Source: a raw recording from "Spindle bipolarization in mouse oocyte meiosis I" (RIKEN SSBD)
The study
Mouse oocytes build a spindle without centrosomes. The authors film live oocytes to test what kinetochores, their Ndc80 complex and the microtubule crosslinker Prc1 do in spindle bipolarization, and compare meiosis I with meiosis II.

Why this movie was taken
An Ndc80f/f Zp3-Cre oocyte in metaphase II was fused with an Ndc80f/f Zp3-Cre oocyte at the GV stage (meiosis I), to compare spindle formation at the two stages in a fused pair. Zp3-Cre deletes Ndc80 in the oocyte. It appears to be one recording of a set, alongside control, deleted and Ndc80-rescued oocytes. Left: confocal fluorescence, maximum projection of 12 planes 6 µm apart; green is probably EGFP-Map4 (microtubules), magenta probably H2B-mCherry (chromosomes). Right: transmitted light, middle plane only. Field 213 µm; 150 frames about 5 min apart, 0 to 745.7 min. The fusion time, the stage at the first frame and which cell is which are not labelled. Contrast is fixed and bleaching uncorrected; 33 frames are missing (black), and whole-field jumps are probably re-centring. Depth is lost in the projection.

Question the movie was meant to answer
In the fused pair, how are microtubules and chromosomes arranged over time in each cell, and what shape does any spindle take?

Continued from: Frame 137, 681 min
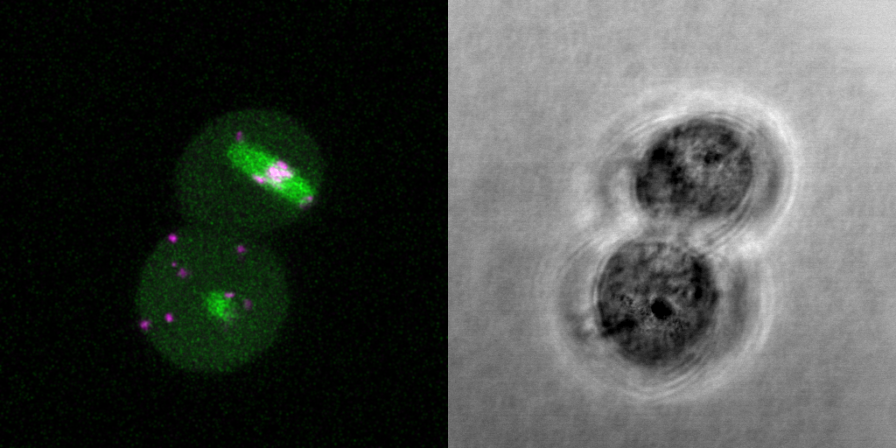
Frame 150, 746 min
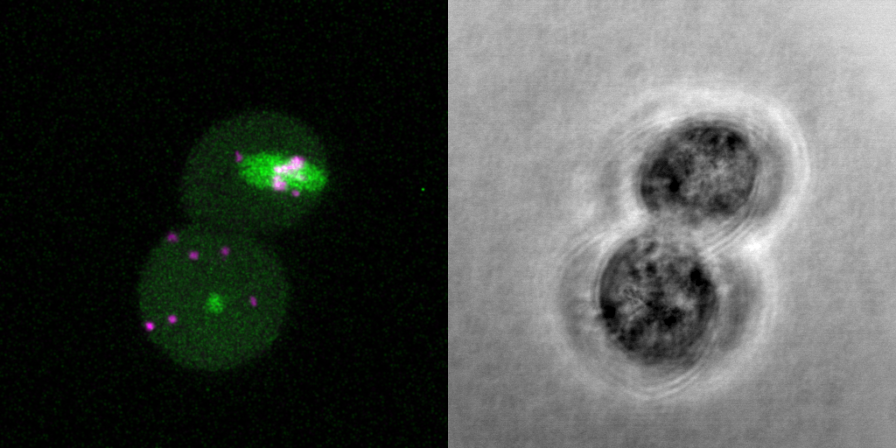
The metaphase II oocyte ends the recording with a single bipolar spindle, so its microtubule array stays two-ended for over 12 h despite Ndc80 deletion. The spindle swings about 25°, mostly by 701 min, then shortens from roughly 48 to 42 µm and broadens by about a tenth. Modest tilting could explain the shortening but not readily the broadening, so its bundles may be splaying slightly. Its chromosomes string along the spindle by 711 min, then regather into an oblique, lobed band without anaphase separation. One polar chromosome stays near its pole. The other is probably left behind between 686 and 691 min: the pole swings away while a chromosome some 5 µm from its last position remains on the flank. Its hold on the pole was therefore weak, and my tethering case was too strong. Another chromosome slides out of the group to the inner pole by about 716 min and is no longer there by 741 min, so single chromosomes still wander along the microtubules.

The meiosis I Map4 patch shrinks and dims to about 8 µm, and its main chromosome group is gone from view. The spindle probably lies end-on and partly beyond the imaged depth, but disassembly remains possible. Two partner-side strays drift 8–10 µm in different directions, while others barely move, suggesting local flow. The boundary persists.

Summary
Mouse oocytes lack centrosomes, so motors and crosslinkers must sort microtubules around chromosomes into two poles, normally helped by kinetochores: Ndc80 recruits Prc1 to them and is needed for meiosis I bipolarization (PMC12214816). Here both partners come from the Ndc80-deleting background. Cytoplasmic Map4 and H2B, unequal at the start, converge from the first frames and are nearly equal by about 200 min, so the cells probably share cytoplasm although a boundary line persists. The metaphase II oocyte starts with a bipolar spindle and scattered chromosomes. It keeps one elongated spindle to 746 min, apart from rounder views at 440–470 min, probably end-on. Its chromosomes repeatedly form oblique bands (135, 290 and 510 min) and spread again, probably partly because an oblique sheet rolls in projection.

The GV-stage oocyte forms Map4 foci from 15–20 min, condenses its chromatin from about 40 min and releases nuclear H2B at 40–45 min, which marks envelope breakdown. By 65–75 min it has one microtubule mass, which slims into a narrow, roughly bipolar spindle by 245 min. It gathers some chromosomes mid-spindle and leaves others outside. After about 640 min it becomes a small patch of Map4, probably tipped end-on and partly out of the imaged depth. Neither spindle shows anaphase separation.

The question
The metaphase II spindle is elongated and bipolar, mostly 31–48 µm long, with tapered or blunt ends, imperfectly aligned chromosomes and distant strays (0, 135, 335, 746 min). The meiosis I oocyte first makes a broad, blunt array with scattered chromosomes (135 min), then a narrower, roughly bipolar spindle with a central group and strays (245–335 min). Its later shortening (485 min) and final patch (746 min) cannot be separated from tilt and depth loss. Two unfused Ndc80-deleted oocytes of the same study still had irregular, many-armed arrays until about 370 min and clear elongated spindles only by about 535–620 min, while an unfused control and a rescued oocyte elongated by about 315 min. The fused meiosis I spindle became bipolar earlier than either deleted one, as expected if metaphase II cytoplasm supplies a factor that makes Ndc80 dispensable. One pair cannot establish this, nor name the factor.

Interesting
First, stray chromosomes in both oocytes have no clear Map4 array: Map4 at them averages only a few per cent above the nearby cytoplasm. In sharper recordings of unfused deleted oocytes, thin Map4 bundles reach some outlying chromosomes, so faint ones could be missed here. A lone chromosome may nucleate too few microtubules, or the main spindle may outcompete it. I am fairly sure there is no large array, but not of the cause. High-resolution tubulin imaging and a RanGTP sensor around strays would test it.

Second, the meiosis I oocyte shows no anaphase for roughly ten hours after envelope breakdown, while its spindle is readable. Emi2 from the partner could hold it, because Emi2 must normally be degraded to avoid an untimely arrest in meiosis I (PMC11811201). However, two unfused deleted oocytes and a rescued one also show no anaphase by the end of their recordings, while an unfused control divides at about 475–515 min, so partner factors are not needed to explain it. Confidence in an Emi2 effect is low. Cyclin B1 or securin reporters and Emi2 depletion in the partner would help.

Third, the metaphase II spindle travels some 290° around its cell in one sense by 170 min, reverses after about 200 min, and by 315–335 min its midpoint lies only about 5–6 µm from the cell centre in projection. Some cortical strays move with it while others barely move. Metaphase II mouse oocytes normally have cell-wide streaming driven from the Arp2/3-rich actin cap (PMC4966953); weak anchoring combined with such flow could explain the travel. I am confident of the movement and only moderately of flow. Arp2/3 inhibition with 3D granule tracking would test it.

